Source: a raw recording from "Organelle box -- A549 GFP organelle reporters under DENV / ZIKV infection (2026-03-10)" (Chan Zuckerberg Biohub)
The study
Live A549 human lung adenocarcinoma cells, each well carrying one GFP-tagged organelle marker, were imaged in 3D every 6 h on a spinning-disk confocal, with Dengue virus, with Zika virus or uninfected (two control wells). The collection lets one marker be compared across conditions. For this marker there are 16 Dengue fields, 16 Zika fields and 31 uninfected fields.

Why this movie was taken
It is one field of the Dengue well (C2), not chosen for what it shows. Left panel: GFP-tagged H2BC21, a histone marking chromatin, as a maximum projection that may not span the cells' whole depth. Right panel: label-free phase of the same field, one plane. Both are grey; 0.353 µm per pixel. There are only 4 frames, at 0, 6, 12 and 18 h after the first frame. Filming began a few hours after virus was added; the exact delay and dose are not given. No channel shows which cells are infected. Contrast is fixed, with gamma 0.7 on fluorescence, and the brightest parts can saturate. Bleaching, drift and focus are uncorrected. Cells can move, divide or detach unseen between frames, and fields of one well may overlap.

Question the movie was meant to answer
Do the nuclei, their chromatin signal, and cell shape and number change over 18 h in a Dengue-exposed well, and if so, how does this compare with Zika and uninfected wells?

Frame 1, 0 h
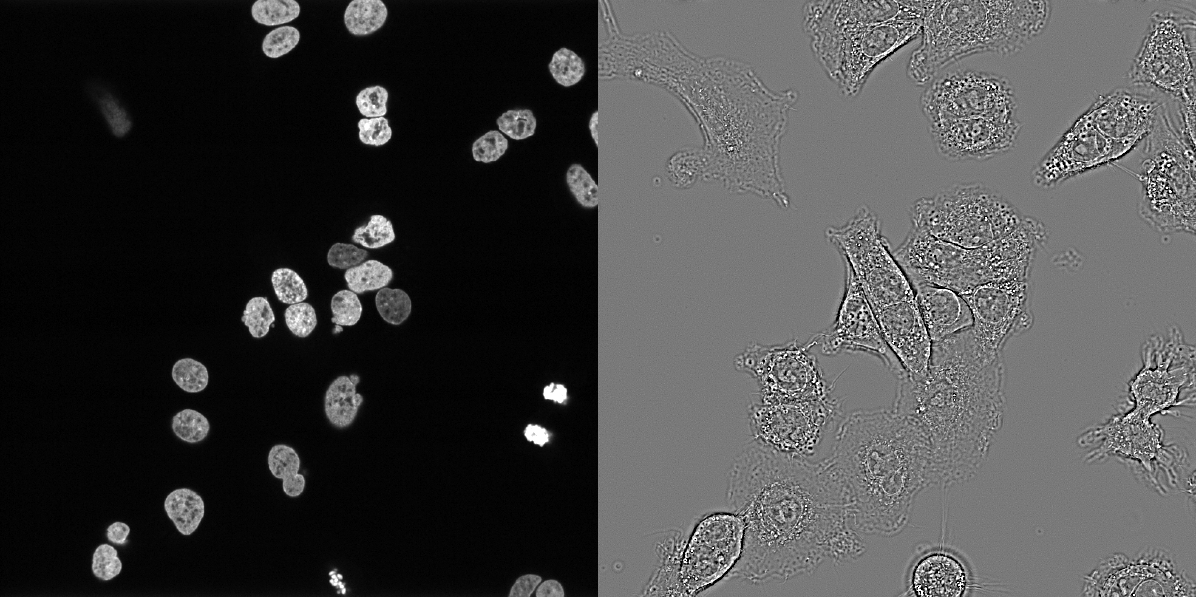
These A549 cells are a spreading, dividing epithelial cancer line, and their GFP-tagged H2BC21 sits in nucleosomes, so its signal reports where chromatin lies and how tightly it is packed. Dengue, an RNA virus, is known to copy its genome in the cytoplasm on remodelled ER membranes, although its capsid and NS5 proteins enter nuclei. In liver cells the capsid binds core histones, H2B among them, and blocks nucleosome assembly when overexpressed, while histone oligomers survived in cells that were only infected (PMC3164731). A chromatin change could therefore be direct or, as likely, follow stress, cell-cycle disturbance or death, and the Zika and uninfected wells are needed to attribute it to Dengue.

A few hours after exposure, the population looks adherent and proliferating. Most nuclei are in interphase, with textured chromatin and dark gaps, the larger of which are probably nucleoli. One cell is in late division: two compact, intensely bright chromatin masses lie in daughters joined by a narrow waist, their edges blebbed and ruffled as they respread. Another has rounded up around condensed chromosomes, consistent with prometaphase or metaphase. A spindle-shaped cell away from the cluster and an oval cell near the edge each seem to enclose two nuclear bodies; they may be recent sisters or binucleate cells.

Several nuclei carry lobes, buds or small satellite bodies resembling micronuclei. Such defects are common in aneuploid cancer lines, so at this early time they are more likely background than viral damage. Nuclear brightness varies among neighbours, probably through unequal reporter expression. I see no clear death, and nothing identifies infected cells.

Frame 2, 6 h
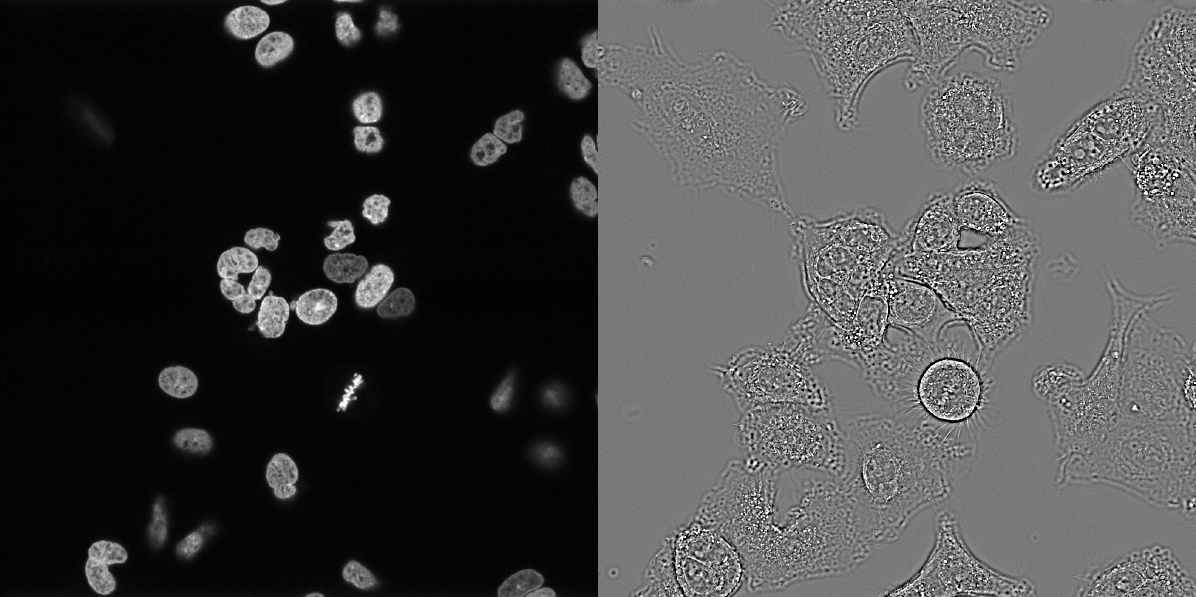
The population kept cycling through these 6 h, so nothing here points to a general cell-cycle block or wave of death. The late-division pair has flattened and respread, and its compact chromatin has given way to diffuse interphase nuclei; their dimness probably also reflects their lying outside the sampled depth. The earlier mitotic cell is no longer rounded; a spread cell occupies its place. Several single nuclei now have two smaller ones at their sites, both inside the central cluster and away from it, suggesting unseen divisions.

A new cell has rounded on retraction fibres around an edge-on metaphase plate. It lies where a large nucleus with small buds (about 180 µm²) was, so that cell has probably entered mitosis despite its abnormal shape.

Near the central cluster, unequal nuclear bodies now form a ring, with no clear cell border between them. Faulty chromosome segregation or mitotic slippage in one cell could produce this, as could fusion or the crowding of several cells; the gap hides its origin.

Other abnormal nuclei are changing shape without a mitosis being seen. The nucleus below the metaphase cell has drawn in much of its lobe. In the oval cell the small and large bodies have become two lobes of similar size, meeting along a line. In the spindle-shaped cell both nuclei remain, but one has begun to bud. None of this is specific to Dengue without the other wells.

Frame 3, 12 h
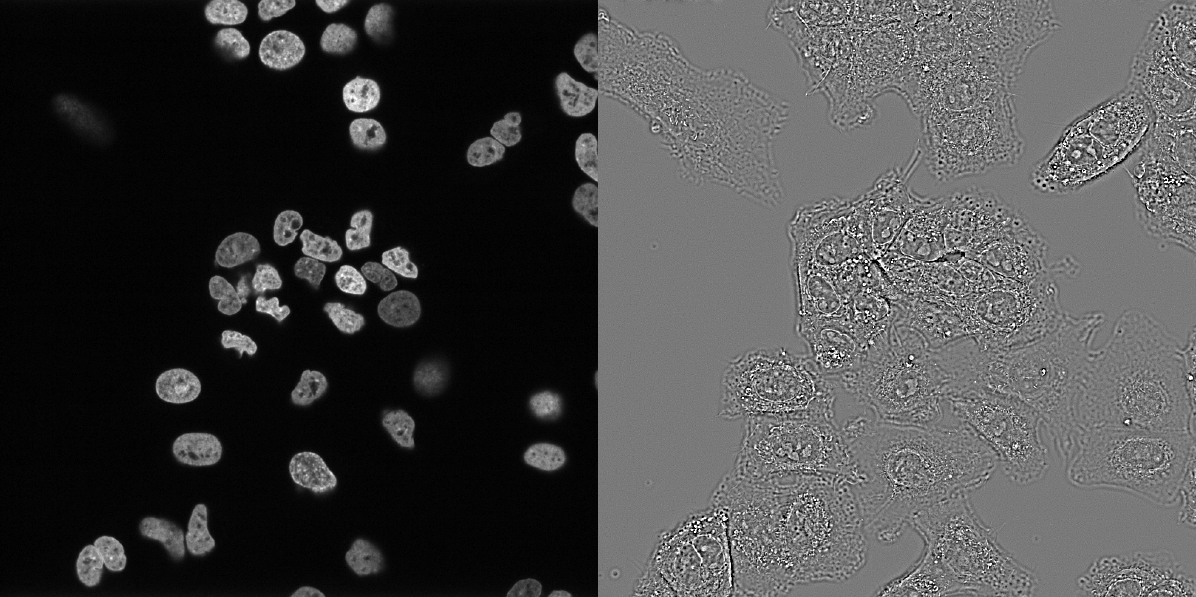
The population is still dividing and spreading, with no visible wave of death. The metaphase cell has most likely completed division: two flat cells, each with an interphase nucleus, now flank its former place, and their nuclei match in size (about 110 µm²) and chromatin signal, as sisters would. Their angular, notched outlines probably reflect nuclear re-formation and crowding.

In the central cluster, nuclei have become more numerous, and many are smaller and irregular. Unseen divisions probably contributed, but migration and overlap prevent secure lineage tracing. The nuclear ring is gone, replaced by a bilobed nucleus and separate bodies; dispersal of several cells' nuclei would fit as well as division, leaving a single-cell origin doubtful.

In the oval cell the two lobes now look like two abutting nuclei, so it may be binucleate. The spindle-shaped cell still holds two nuclei, and the bud on one of them is more distinct, so a nucleus can bud over 12 h without a visible mitosis. Another nucleus, apparently the lobed one below the metaphase cell, has enlarged to about 180 µm², with granular chromatin and no visible bud; a second large, granular nucleus lies in the group of cells above the cluster. Both would fit cells late in interphase or starting to condense their chromosomes.

No mitotic figure is visible now, but one sparse time point cannot show a block. Nothing yet singles out Dengue.

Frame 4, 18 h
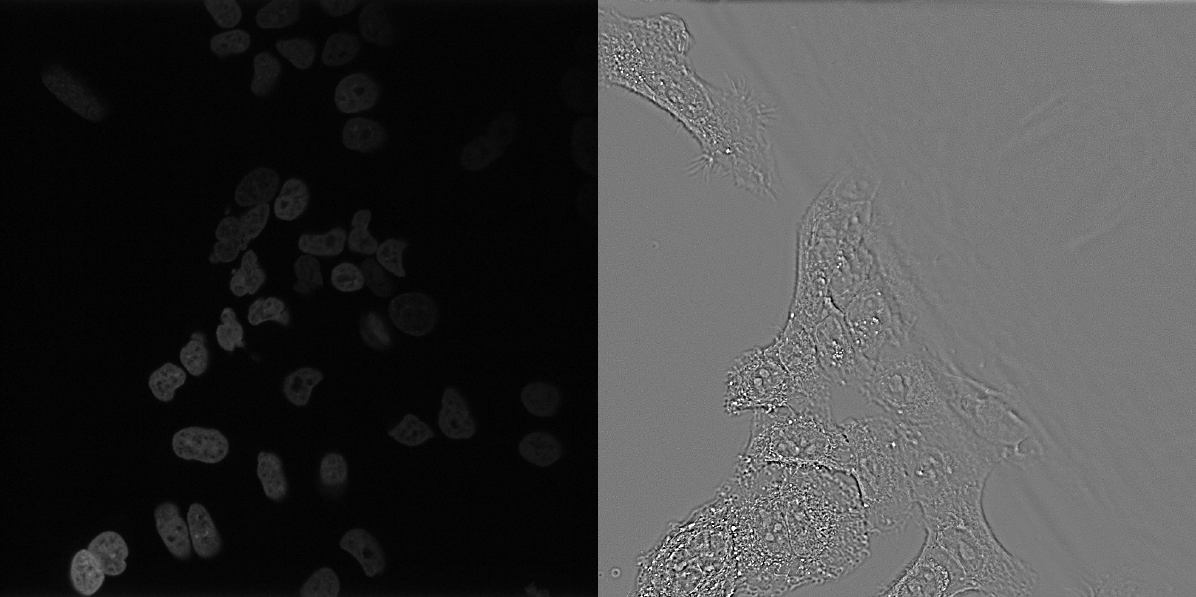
The cells are still largely in interphase, and the apparent collapse of chromatin signal and loss of half the sheet probably are not biological. H2BC21 dims in nearly every nucleus: those in the corner best seen in phase keep roughly 30–60% of their earlier signal, while those near or beyond a diagonal boundary, where phase becomes featureless, keep only about 2–7%. Yet nuclei persist where phase shows no cells, and about as many are present as 6 h before. Another field of this Dengue well shows the same diagonal loss at this time, while a third stays bright, so poor optical coupling or an obstruction fits better than histone loss or mass detachment.

Where nuclei remain resolvable, they keep clear outlines, chromatin texture and nucleolus-like gaps, without clear apoptotic fragmentation, although several in the cluster stay lobed. The granular nucleus below the central cluster is replaced by two smaller ones, and so is the large granular nucleus above it, supporting late interphase followed by unseen division, though migration is possible. One dim cluster nucleus contains a bright bar, but ordinary chromatin surrounds it and it is scarcely brighter than a neighbouring interphase nucleus, so a fold or overlap is more likely than a metaphase plate.

On the better-imaged side, the isolated spread cell has narrowed, leaving spiky retraction fibres, and the cluster's free edge looks taut and concave. Migration or contraction could explain both; neither identifies Dengue, and brightness here cannot be compared with Zika or uninfected wells.

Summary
H2BC21 packs into nucleosomes, so it follows chromatin as A549 cells condense it for mitosis and loosen it again in interphase. At 0 h one pair was in late division and another cell had rounded around condensed chromosomes. By 6 h the pair had respread with diffuse interphase nuclei, and a new cell had rounded around a metaphase plate where a budded nucleus had been. By 12 h that cell had most likely produced two flat daughters. Visible nuclei rose from roughly 30 at 0 h to the mid-40s at 12 h; unseen divisions probably explain much of this, with migration and nuclei moving into the sampled depth also contributing. The central cluster became more crowded and its nuclei more irregular. At 18 h chromatin signal fell almost everywhere and phase lost cells beyond a diagonal boundary, but about as many nuclei remained as at 12 h, making an optical fault more likely than death or detachment. Two large granular nuclei were each replaced by two smaller ones, so division probably continued. A bright bar in one nucleus was probably a fold, not a metaphase plate.

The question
This movie answers the question partly. From 0 to 12 h nuclei increased, mitosis ran its course, most interphase nuclei kept textured chromatin with nucleolus-like gaps, and cells stayed spread, without visible mass death. Nuclear shape became more irregular mainly in the crowded cluster. The 18 h frame shows that most nuclei persist, but cannot give reliable brightness or full cell outlines. The fall in mitotic figures (two events at 0 h, one at 6 h, none at 12 h) is too sparse to show a block.

A few comparison fields point the same way. From 0 to 12 h, nuclei rose from about 33 to 40 in a Zika field, from 21 to 26 and 36 to 45 in two uninfected fields, and from 17 to 28 and 19 to 24 in two other Dengue fields. Lobed or notched nuclei also occur in the uninfected and Zika fields. One uninfected field likewise goes from a mitosis at 0 h to no clear figure later. The 18 h dimming recurs in one of the two other Dengue fields, with the same diagonal phase loss, but not in the other or in the Zika and uninfected fields. None of this shows a Dengue-specific change, but so few fields, with infected cells unidentified, cannot exclude one, including a direct effect of capsid on histones.

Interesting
1. One spindle-shaped cell appears to hold two nuclei from 0 to 12 h without visible mitosis while others divide; both nuclei are still there at 18 h, and one grew a bud on the way. It may be binucleate and arrested: in A549 cells, failed cytokinesis can trigger p53- and p21-dependent arrest (PMC5287111), although untransformed fibroblasts could keep cycling (PMC554097), and 18 h may be less than one cycle. Confidence is moderate to low, since two tightly apposed cells could look alike. A membrane marker, frequent imaging and p21 staining would test it.

2. The budded nucleus apparently entered mitosis by 6 h, and its probable daughters have notched or angular nuclei at 12 and 18 h. The defect may be passed on, or crowding may bend the nuclei. Confidence is moderate for the division and low for the cause. Imaging every 5–10 min, with lamin and centromere markers, would separate these.

3. The ring of unequal nuclear bodies at 6 h, gone by 12 h, could reflect faulty mitosis, cell fusion or clustered cells. Confidence is low. Full-depth stacks with a membrane marker, plus viral antigen staining and counts across all wells, would show its origin and any link to Dengue.

